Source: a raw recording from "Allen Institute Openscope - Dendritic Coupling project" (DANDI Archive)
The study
Awake head-fixed mice, free to run on a wheel, watch Gabor-patch sequences or natural movies while two depths of a visual cortical area are imaged at once with a dual-beam two-photon mesoscope. Mice are habituated to the patterns, which are violated in later sessions. The collection was made to ask whether coupling between apical dendrites and cell bodies depends on how well visual input matches predictions.

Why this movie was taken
It is one recording of many, not chosen for what it shows. Female mouse 621602 (Rbp4-Cre;Camk2a-tTA;Ai93, 165 days old), posteromedial visual area (PM); GCaMP6f in layer 5 pyramidal neurons, brighter when calcium rises. Left: nominal depth 18 µm, aimed at apical dendrites. Right: 305 µm, aimed at cell bodies. Bright cells can ghost at the same spot in the other panel. Movies, all in the habitual forward direction: 'flower' 0.7-9.8 and 10.8-19.8 s, 'Touch of Evil' 20.8-29.8 s, 'worms' 30.8-39.8 s, 'flower' from 40.8 s; 1 s blank between. Recorded running speed is 0 throughout. Excerpt of 42.55 s, 160 frames, each averaging 3 raw frames taken at 11.2 Hz, so fast events are blurred; motion-corrected and denoised by the authors, fixed contrast set separately per panel, gamma 0.7. Scale not recorded.

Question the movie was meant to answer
Which dendritic and somatic structures change in brightness during the familiar movies, when, and do changes in the two planes coincide?

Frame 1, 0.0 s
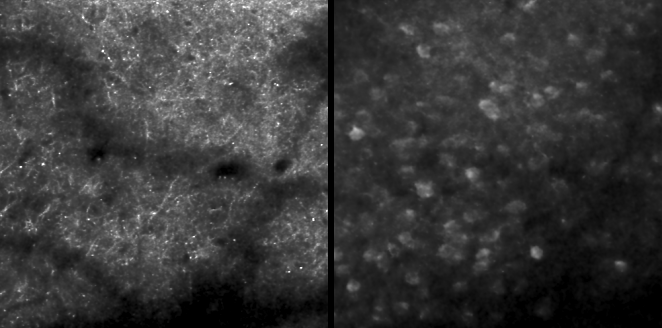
Layer 5 pyramidal neurons in PM link two levels of cortex: a soma at depth, and an apical dendrite that climbs to layer 1 and branches into a tuft. Bottom-up input arrives largely on the basal and perisomatic dendrites, while the tuft receives much long-range feedback. In other work, back-propagating spikes carry somatic activity up the trunk, and tuft calcium spikes can drive bursts at the soma. Spikes and dendritic events admit calcium, which GCaMP6f reports within tens to hundreds of milliseconds and which clears over roughly a second. The experiment asks whether tuft and soma activate together while this stationary mouse watches familiar movies.

The first movie has not begun, so this is a pre-stimulus state. In the superficial plane, fine processes and puncta, probably tuft branches and spines perhaps mixed with axonal boutons, form a dense mesh interrupted by dark bands and holes where blood vessels run or cast shadows. In the deep plane, dozens of somata stand out from dim neuropil; some have darker centres, as expected when GCaMP stays out of the nucleus. A few are clearly brighter, but one frame cannot separate ongoing spiking from strong expression, nor can it match any tuft branch to its soma.

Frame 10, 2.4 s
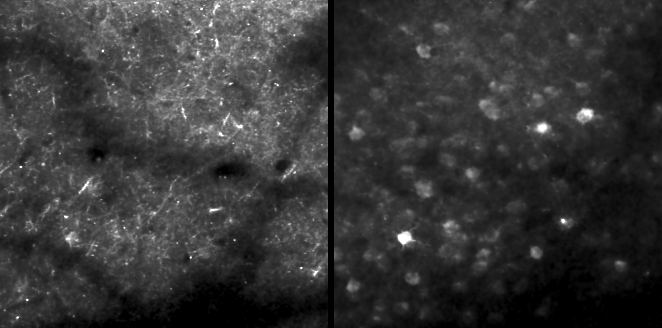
A sparse set of layer 5 neurons fires after the flower movie starts, and tuft branches light up in the same period. One soma had already flared at 0.3 s, before onset, with scattered tuft puncta, so some activity here is spontaneous. The first 0.4 s of the movie brings little change, so this is not a population-wide onset response. By 1.6 s one soma flares and then fades, while another begins a rise that is strong by 2.1 s and persists; two more are bright at 2.4 s, probably from bursts. A tiny spot with a dim halo flares at 2.1-2.4 s, perhaps an apical trunk of a deeper cell, seen end-on.

Several separate tuft segments appear together by 2.1 s, some near the sustained soma's lateral position. They rise in the same frames as both that soma and the tiny spot, so this single event cannot assign a parent: back-propagating spikes could link them, but so could independent tuft input. The round patch in the superficial plane at 2.4 s sits exactly over the brightest soma, so it is probably its ghost.

The bright soma at the left edge dims, suggesting its earlier brightness included residual calcium. The repeat of this movie can test whether the responses are visually driven.

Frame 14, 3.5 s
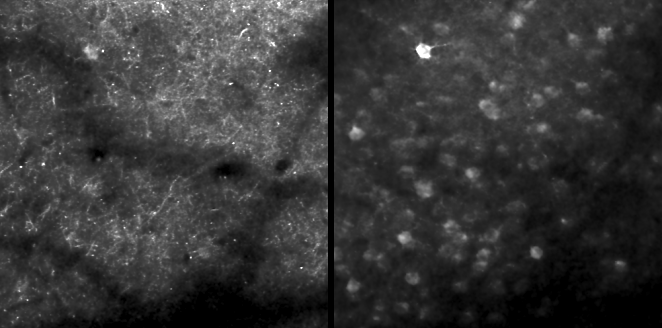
The first group of layer 5 neurons falls quiet and calcium clears, then a different cell fires. The tuft segments lit at 2.4 s are mostly gone by 2.9 s, while the bright somata fade more slowly, to near baseline by 3.2-3.5 s. That lag probably reflects faster calcium clearance from thin branches, which have more membrane per volume, though a stronger somatic signal would also take longer to fade.

At 3.5 s a previously dim soma flares within one averaged frame, along with a thin process leaving it, most likely a dendrite invaded by a spike burst. A second soma brightens moderately at the same time; another, nearby, had begun rising by 2.9 s.

A curved tuft segment and several puncta also appear at 3.5 s, far laterally from the flaring soma, so the timing coincides without showing shared identity. The new superficial patch over that soma is probably its ghost; the earlier patch faded with its own soma, supporting that reading.

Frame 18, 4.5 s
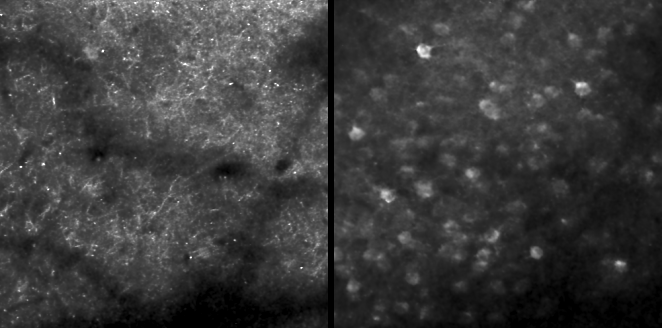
The strongly firing layer 5 neuron reaches its peak at 3.7 s and then recovers as the next cells take over. At the peak, several short processes radiate from its soma beside the longer one, so calcium has probably risen in its proximal dendrites, as expected if back-propagating spikes invade them. Soma and processes then dim steadily to 4.5 s, which suggests the burst ended near 3.7-4.0 s and calcium is being cleared. The superficial patch over it rises and fades in step, further supporting a ghost.

Another soma lights up at 4.0 s and fades by 4.5 s, when three widely separated somata brighten together. The curved tuft segment has gone by 4.0 s, well before the large soma recovers. A new group of fine tuft branches appears at 4.5 s, coinciding with those three somata but lying directly over none. One may be their parent, or feedback may have activated them independently; a single coincidence cannot decide.

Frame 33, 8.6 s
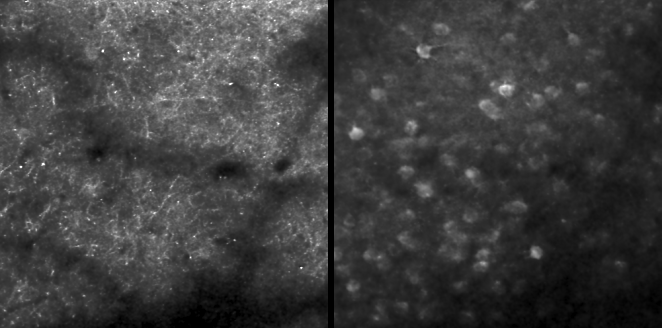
Layer 5 firing passes to new cells, nearly stops, then restarts in two others. Of the three somata that brightened together at 4.5 s, two dim by 5.4 s while the third stays high to 5.9 s with a small second rise, so its spiking probably continued after theirs ended. A compact soma flares at 5.1 s and is mostly recovered by 6.4 s; two others brighten moderately by 5.9 s.

From about 6.4 to 8.0 s, calcium clears and few somata change, although the movie continues. At 8.6 s a ring-shaped soma lights up beside the compact one, which stays dim: adjacent cells fire at different times, perhaps driven by different movie features.

Several short tuft structures flare at 5.1 s, in step with the compact soma and spread around its lateral position, and are almost gone by 5.6 s while the soma is still bright. Back-propagation from that cell could explain them, but another active soma could equally be the parent. No tuft response accompanies the ring-shaped soma at 8.6 s. The superficial patch directly over the compact soma is probably a ghost.

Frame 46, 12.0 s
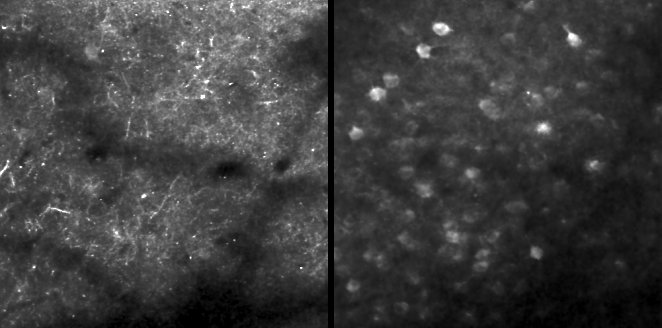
A few layer 5 neurons fire just before the first flower movie ends, and a new set takes over as it restarts. The ring-shaped soma has dimmed by 9.1 s. At 9.6 s three somata flare, the strongest the 3.5 s cell again, with calcium filling its radiating dendrites. These fade markedly by 10.2 s while its soma stays bright into the repeat, probably because thin branches clear calcium faster. Superficial patches over two of these somata are probably ghosts. A cluster of short tuft segments lights up with them, offset from every active soma.

Other tuft segments brighten at 10.2 and 10.7 s, during the blank, so they may reflect spontaneous, delayed or offset activity.

A central soma bright at 11.0 s, 0.2 s into the repeat, also began its rise in the blank. Three somata light up by 11.5 s. By 12.0 s one has nearly faded as its neighbour brightens, and two more have risen. One of these is the soma that stayed bright at 2.1 s, now firing 1.2 s into the repeat against 1.4 s into the first showing. Several of the tuft branches lit then return beside it. Repetition of the same soma with the same branches makes back-propagation within one neuron, or a stable shared input, more likely than chance overlap.

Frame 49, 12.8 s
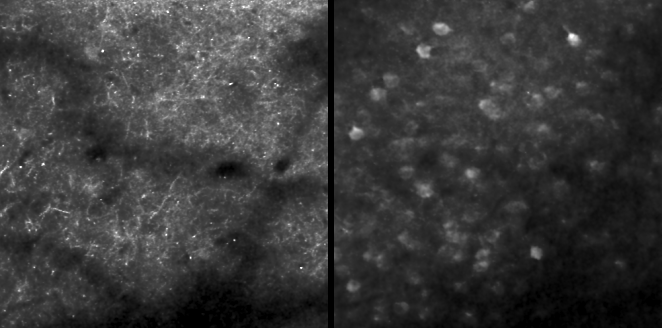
The group of layer 5 neurons that fired early in the repeat is now mostly recovering, and tuft activity collapses with it. One soma fades steadily from 12.0 s, and another fades sharply after 12.3 s. The cell with a visible proximal dendrite, already active at 9.6 s, brightens further at 12.3 s before dimming, so its spiking probably lasted slightly longer. The soma at the left edge holds an almost steady, raised level. A small branched process at the somatic depth is still bright at 12.3 s and then fades, without a visible parent.

In the tuft plane, the central puncta and short segments are bright through 12.3 s but largely gone by 12.6 s, while a longer branch fades more gradually to 12.8 s. Different calcium loads or event durations could explain this.

Tuft segments were also lit 1.4-1.7 s into the first showing, close to the 1.2-1.5 s here, and some are the same branches. That strengthens the hint that their activity is tied to time in the movie. The match is partial: other branches lit at 2.1 s, and the tiny deep spot that flared with them, stay dark, so the response is not a fixed pattern.

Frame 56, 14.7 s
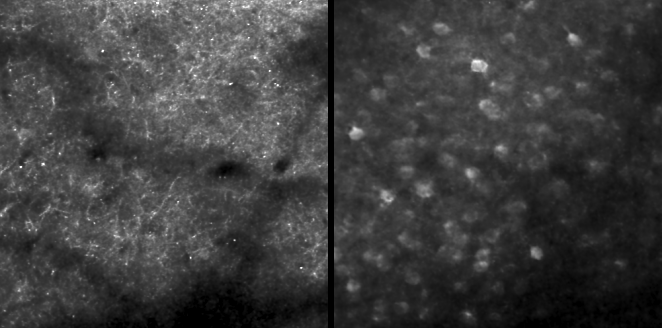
Layer 5 activity settles for almost two seconds, then three separate neurons fire almost together. From 12.8 to 14.2 s no soma clearly flares. The cell with the proximal dendrite and the two bright somata across the field from it dim gradually, as expected if spiking has slowed and calcium is being cleared, while the left-edge soma stays high, perhaps still firing. One ring-shaped soma brightens faintly at 14.5 s, then flares by 14.7 s, joined by two more. The abrupt rise suggests bursts, and the darker interior fits GCaMP kept out of the nucleus.

This trio appears 3.9 s into the repeat, and three separated somata also lit up 3.8 s into the first showing. Only one cell belongs to both trios; it peaks 4.1 s into the first showing and 3.9 s into the second. That cell is the best timing evidence so far for visual drive, while the other members of the trios differ.

The branched tuft segment fades gradually, and no equally strong tuft response accompanies the trio. Their tufts may lie outside this thin plane, or may not have been strongly invaded.

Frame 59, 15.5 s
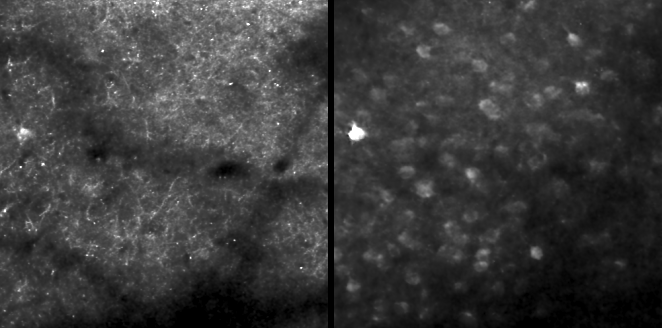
The left-edge layer 5 neuron moves from a raised, steady calcium level into a strong burst as the trio recovers. Its soma changes little through 15.0 s, jumps by 15.3 s and grows brighter still at 15.5 s, with short processes lighting around it, so spiking probably continued across both frames and calcium rose in its proximal dendrites. A second soma, far across the field, flares at 15.3 s and holds at 15.5 s. The trio is still lit at 15.0 s and much dimmer by 15.3 s, consistent with brief bursts followed by clearance.

The superficial patch directly over the left-edge soma appears with it and is probably its ghost. A small tuft segment farther along the same side also brightens by 15.3 s; it is not directly over the soma, so it could belong to this cell or be independently driven.

The far soma is the cell that stayed high from 4.8 to 5.6 s. It peaks 4.1 s into the first showing and 4.5 s into this one, so a second neuron now repeats its timing within about half a second. The left-edge cell had no such burst in the first showing, so much of the activity is not repeated.

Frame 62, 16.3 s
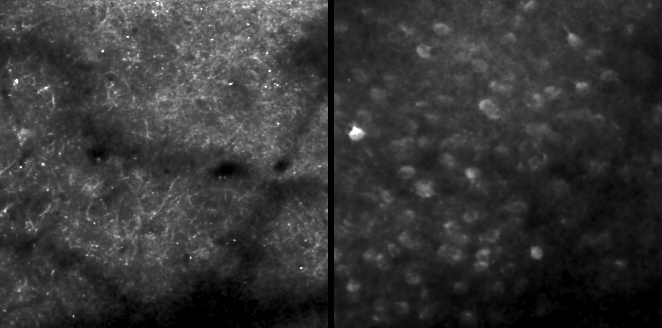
The bursting layer 5 neurons stop or slow their firing and begin clearing calcium, while a few tuft structures become active on their own schedule. The left-edge soma dims gradually from 15.5 s but is still very bright at 16.3 s, and its short processes fade sooner. The soma that flared across the field is close to baseline by 16.1 s, so it probably took a smaller calcium load. The superficial patch over the left-edge soma weakens with it, again as a ghost would.

A cluster of tuft puncta brightens at 15.8 s. By 16.1-16.3 s a punctum and short branch segment light up laterally near the left-edge soma, with no soma newly flaring. Because that soma is already recovering, back-propagation from its burst is an unlikely cause; local tuft input or an unseen parent cell could explain it. A tiny speck that appears in the deep plane directly beneath this punctum is probably its ghost, though a trunk is possible.

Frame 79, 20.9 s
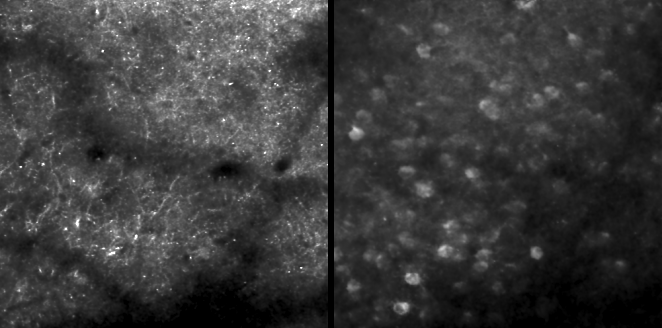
Single layer 5 neurons fire in turn and recover until the repeat ends, then several somata and tuft branches become active together around the new movie's onset. The cell with the visible proximal dendrite flares by 17.1 s alongside a ring-shaped soma. Another soma is strongly bright by 17.9-18.2 s, while the left-edge soma clears calcium slowly. These bursts come 6.3 and 7.1 s into the repeat, matching a quiet stretch of the first showing. The strong response that came 8.6-8.9 s into the first showing is also absent at the same point of the repeat, about 19.5 s. Repeated timing therefore holds for a few cells, not for the late population response.

At 19.3 s a short tuft segment lights up without an overlying match to the modest soma flare. It lies at the same place as one lit at 2.1-2.4 s, but now flares without the others of that group, as a branch-limited event or a different crossing process could. Activity is low at 20.1 s, during the blank.

Several tuft segments and one lower-field soma are already rising at 20.6 s, still in the blank, and are stronger at 20.9 s, when three neighbouring somata are bright. This episode therefore started before the movie and is not an onset response. One tuft cluster lies directly over a soma and may include its ghost, but others do not. Shared input or back-propagation could couple them.

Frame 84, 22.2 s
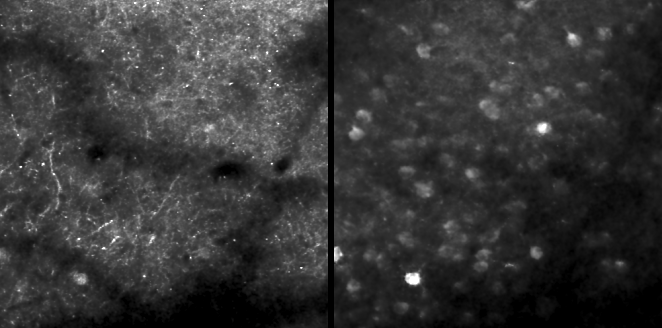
The brief tuft and somatic episode near movie onset ends, and about a second into 'Touch of Evil' a stronger one recruits both planes. The 20.9 s tuft segments are largely gone by 21.4 s, and their neighbouring somata dim over the same frames. A beaded branch lights up at 21.4 s, before any strong somatic flare. Two widely separated layer 5 somata start rising at 21.7 s and become intensely bright by 21.9 s; one shows calcium in short proximal processes, as expected from a burst.

The upper of the two is the soma that fired at 2.1 and 12.0 s, now 1.1 s into a different movie, and several of the same tuft branches light beside it for the third time. That repeated pairing is the strongest sign yet of one neuron's soma and tuft activating together. Its timing therefore follows movie onset rather than flower content.

A long tuft branch, rising from 21.7 s, peaks at 21.9 s near the lower soma with several shorter segments, some of which also rose with that soma at 20.9 s. Parentage remains anatomically untraced, and averaging hides whether dendrites or somata led. By 22.2 s these branches dim while both somata stay bright, repeating the faster dendritic recovery, as a different soma flares at the field's edge. The round superficial patches directly over the two bursting somata are probably ghosts.

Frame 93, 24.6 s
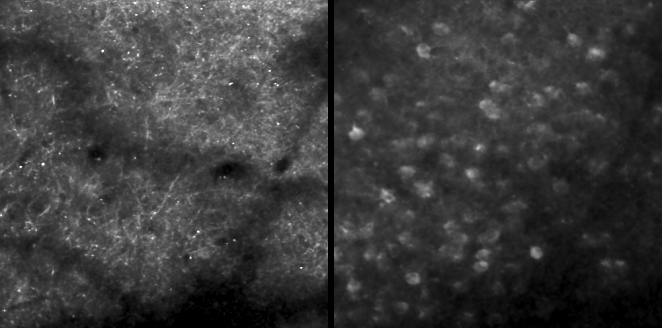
The layer 5 cells and tuft branches recruited early in 'Touch of Evil' clear their calcium, and a quiet period follows before a group of three lights up. The long tuft branch is nearly gone by 22.5 s, while the two bursting somata are still bright then and fall close to baseline by 23.0 s. The round superficial patches over them vanish in step, as ghosts would.

At 23.5 s one soma brightens briefly, together with a short tuft segment nearby but not directly above it; both are gone by 23.8 s. Back-propagation or shared input could explain this pairing, but it is weak and happens once.

At 24.6 s a ring-shaped soma, a compact spot that may be a small soma or a trunk in cross-section, and a distant soma light up together, without an obvious tuft response. The ring-shaped soma is the shared member of the trios at 4.5 and 14.7 s, so it has now fired about 4 s into all three movies, although this one shows different content. Its repeated timing is therefore evidence for locking to movie onset or elapsed time, not to the flower scene. The compact spot follows no such rule: it also flared at 1.6 and 11.5 s, less than a second into each flower showing.

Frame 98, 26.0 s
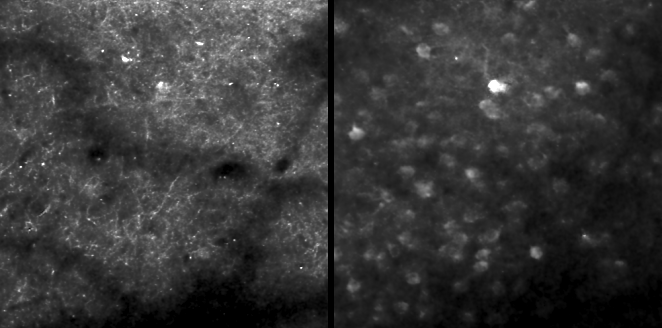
Layer 5 firing passes from the trio to two other neurons in turn, and the second fires alongside a bright pair of tuft structures. Of the trio, the ring-shaped soma brightens further at 24.9 s before dimming, while the compact spot is nearly gone by then. That quick loss favours a thin trunk seen end-on over a small soma. Another soma flares at 25.2 s, then slowly clears calcium; it is the cell of 4.8 and 15.3 s, again about 4.4 s into the movie.

At 25.7 s a central soma begins to rise, and by 26.0 s it is intensely bright with a thin dendrite visible, so spiking probably continued across both frames. This is the compact soma of 5.1 s, and the two short tuft structures bright at 25.7 s are ones that flared with it then, on either side of its lateral position. The same soma and the same pair, together twice and otherwise mostly dark, suggest branches of one neuron, though shared input to different cells is not excluded. Back-propagation or tuft-driven firing could link them; averaging and the soma's slower build-up prevent ordering them.

The superficial patch directly over the soma at 26.0 s is probably its ghost. Conversely, the deep speck beneath one tuft structure appears with it and is probably the tuft's ghost.

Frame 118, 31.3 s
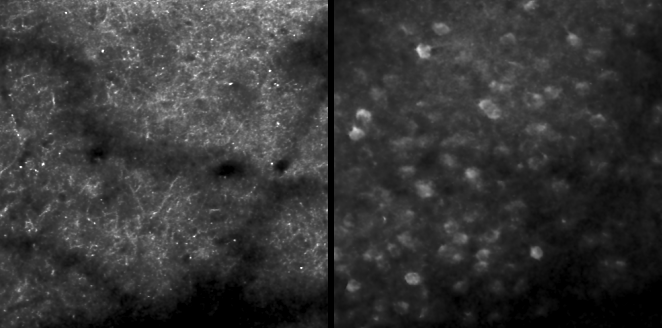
Activity in the two planes now often separates: tuft branches light up without a matching soma, while layer 5 somata keep firing in turn. The central soma is still bright at 26.8 s, but its thin dendrite has faded and the nearby tuft pair has gone. The cell with the proximal dendrite flares from 26.5 s and is near baseline by 27.8 s.

A tuft branch and neighbouring puncta elsewhere are bright from 26.8 to 27.8 s, outlasting that somatic flare. Repeated or prolonged local calcium entry could explain this, so faster tuft recovery, stressed earlier, is not a general rule. Other tuft segments light up at 28.3-28.6 s with no clear somatic flare, from local dendritic events or parents outside the imaged plane. The second is likelier on other evidence: in V1, almost every tuft event was also seen in the same cell's soma [PMC6974354].

One soma bursts strongly at 28.9 s, the cell that also fired at 11.5-11.8 s, and no comparable tuft response follows in that frame. A second soma joins at 29.4 s with a branched tuft cluster that overlies neither. Two lower somata brighten at 30.2 s, during the blank, with a small branched tuft structure beside them, so some firing may be spontaneous or delayed. At 31.3 s, 0.5 s into 'worms', three separate somata brighten while the beaded branch of 21.4 s reappears faintly, an ambiguous coincidence.

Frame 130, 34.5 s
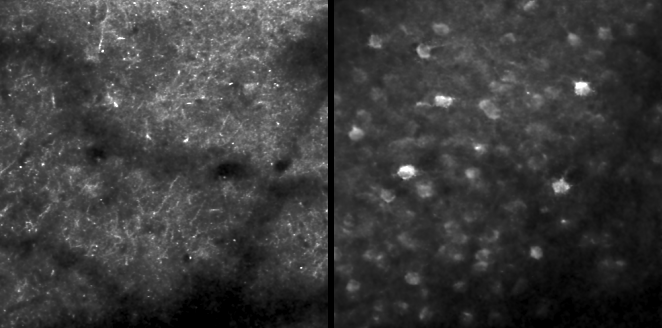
Layer 5 output stays sparse for about 2.5 s, then several separated neurons burst together, 3.7 s into 'worms'. Before that, the cell with the proximal dendrite flares at 32.6 s and fades over the next second, and single tuft and deep-plane processes light up only briefly.

Several short tuft segments begin to brighten at 33.5 s, peak by 33.7 s and are largely gone by 34.5 s. A tiny deep spot flares in step with them. The spot and these segments are the ones that flared together at 2.1-2.4 s, and they have been mostly dark between. Without the soma that fired alongside them then, the set fits one neuron: a trunk seen end-on and its tuft, with the soma outside the imaged plane. Shared input to separate cells remains possible. A curved tuft segment first seen at 3.5 s also returns at 33.7 s, with a soma that was rising beside the flare of that moment.

At 34.5 s four somata are intensely bright, some with calcium in proximal dendrites, while different tuft branches and puncta appear. Shared input or back-propagation could link the planes. The faint round patch over one soma is probably its ghost.

One of the four is the cell of 4.8, 15.3 and 25.2 s, now 3.7 s into a third movie. Its timing points to elapsed time since onset rather than to content.

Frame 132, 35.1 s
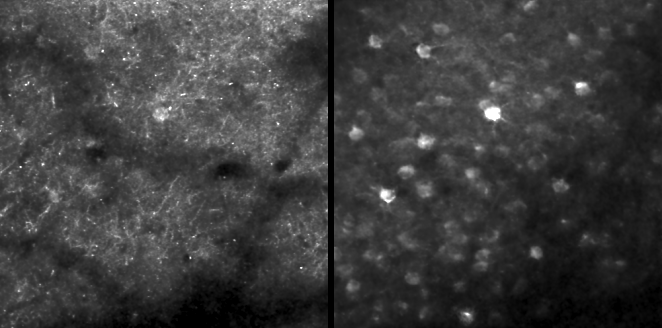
Layer 5 firing passes from the four bursting neurons to a new group within about half a second, while most of the accompanying tuft activity collapses. Of the first four somata, one is near baseline by 35.1 s, two have dimmed strongly and one is still fairly bright, so calcium load or spike duration probably differed between them.

Two other somata are already flaring at 34.8 s. One is the ring-shaped cell of 4.8, 14.7 and 24.9 s, which has therefore fired 3.9-4.1 s into every complete movie, whatever its content. A lower central soma begins to brighten then and becomes intense by 35.1 s, with calcium in short proximal dendrites, suggesting spiking continued across both frames. Its touching neighbour stays dim, so even adjacent cells are recruited separately. Another soma also rises.

The long tuft branch persists at 34.8 s but has faded by 35.1 s, along with several short segments; only a few puncta elsewhere brighten. The round superficial patches directly over the central soma and one earlier-flaring soma are probably ghosts. Strong somatic bursting here therefore comes without a comparably strong visible tuft response, though the tufts may lie outside this plane.

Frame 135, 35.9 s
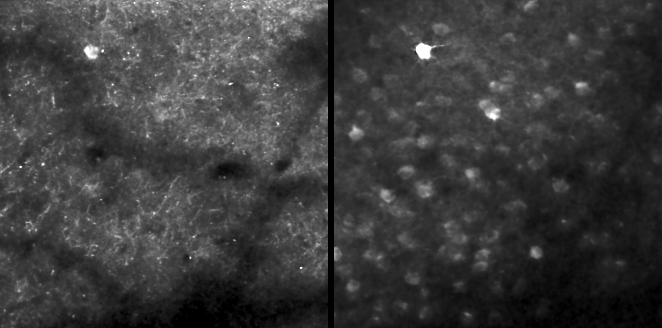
One layer 5 neuron now fires a strong burst largely alone, while the cells that fired before it clear their calcium. This is the cell that burst at 3.5 and 9.6 s, only modestly bright at 35.1 s. By 35.3 s its soma floods with calcium, and by 35.6 s its long dendrite and several fine basal processes are brighter too, probably because back-propagating spikes invade them. The soma saturates the display, hiding its peak, but its dendrites dim slightly by 35.9 s, so firing has probably slowed or stopped.

The lower central soma and the earlier-flaring somata dim steadily. The compact soma just above it, active at 5.1 and 26.0 s, brightens moderately at 35.3 s and fades by 35.9 s, this time without a strong response in its usual pair of tuft structures.

The round superficial patch directly over the bursting soma follows it and dims slightly by 35.9 s, as its ghost would. No tuft branch flares comparably, and none has followed this cell consistently through its three bursts. In V1, the somatic events lost on the way to the tuft are mostly small ones [PMC6974354], so with bursts this strong its tuft probably lies outside the imaged plane; weak invasion is the alternative.

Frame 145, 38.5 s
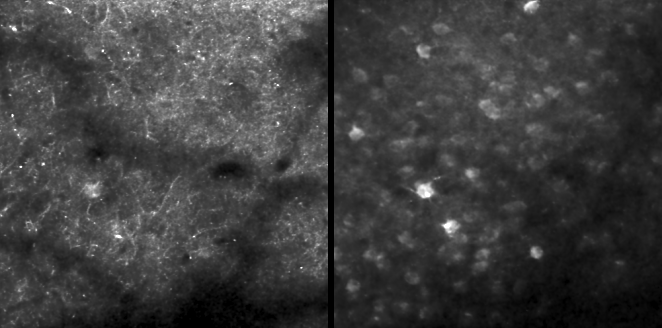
Layer 5 firing nearly stops for about two seconds of 'worms', then three separated neurons burst together. The strongly bursting cell clears its calcium smoothly: its soma is still very bright at 36.4 s, moderate by 37.2 s and only modestly raised at 38.0 s, with no second rise. A large load, and perhaps a few trailing spikes, would explain this slow recovery. Its long dendrite fades sooner, and the round superficial patch over it fades with it, as a ghost would. The central soma recovers too.

No soma clearly flares from 36.4 to 38.0 s. By 38.5 s two somata in the lower half of the field and one at the top edge are bright; the first has calcium in thin processes on opposite sides, probably proximal dendrites.

Short tuft segments light up in a far corner, over none of these cells. Another lies slightly offset from the second soma: perhaps its own tuft, but a ghost contribution is possible. The patch directly over the first soma brightens with it, so its added signal is probably a ghost.

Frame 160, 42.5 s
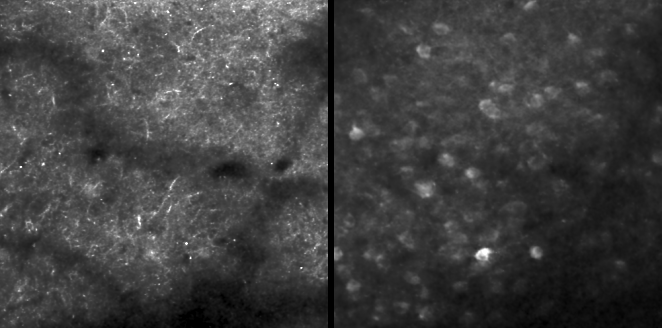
Layer 5 neurons finish their late 'worms' bursts with a brief tuft response, fall quiet across the blank, then restart with the tuft plane early in the third 'flower' showing. The lower-field cell with opposing dendrites keeps firing past 38.5 s: its soma saturates the display at 38.8-39.1 s, while its partner below is already dimming. At 39.3 s three curved tuft branches light up in the lower field as another low soma flares. The strongest burst is by then fading, so it is not clearly their cause. By 39.9 s the branches are gone and the somata are clearing calcium, and the superficial patch over the lower-field cell fades too, as a ghost would.

No soma clearly flares from 39.9 to 41.7 s, so the movie's first 0.9 s again brings no population-wide onset response. By 42.5 s one soma is intensely bright and another modestly raised, as several separated tuft branches light up. Two lie near the bright soma's lateral position but not over it, so parentage is unresolved; the faint patch directly over it is probably a ghost.

This comes 1.7 s into 'flower', when tufts were also active in the earlier showings, but the branches differ. The soma that fired 1.1-1.4 s into three of the earlier movies stays silent here, so locking to movie onset is unreliable even in the cells that show it.

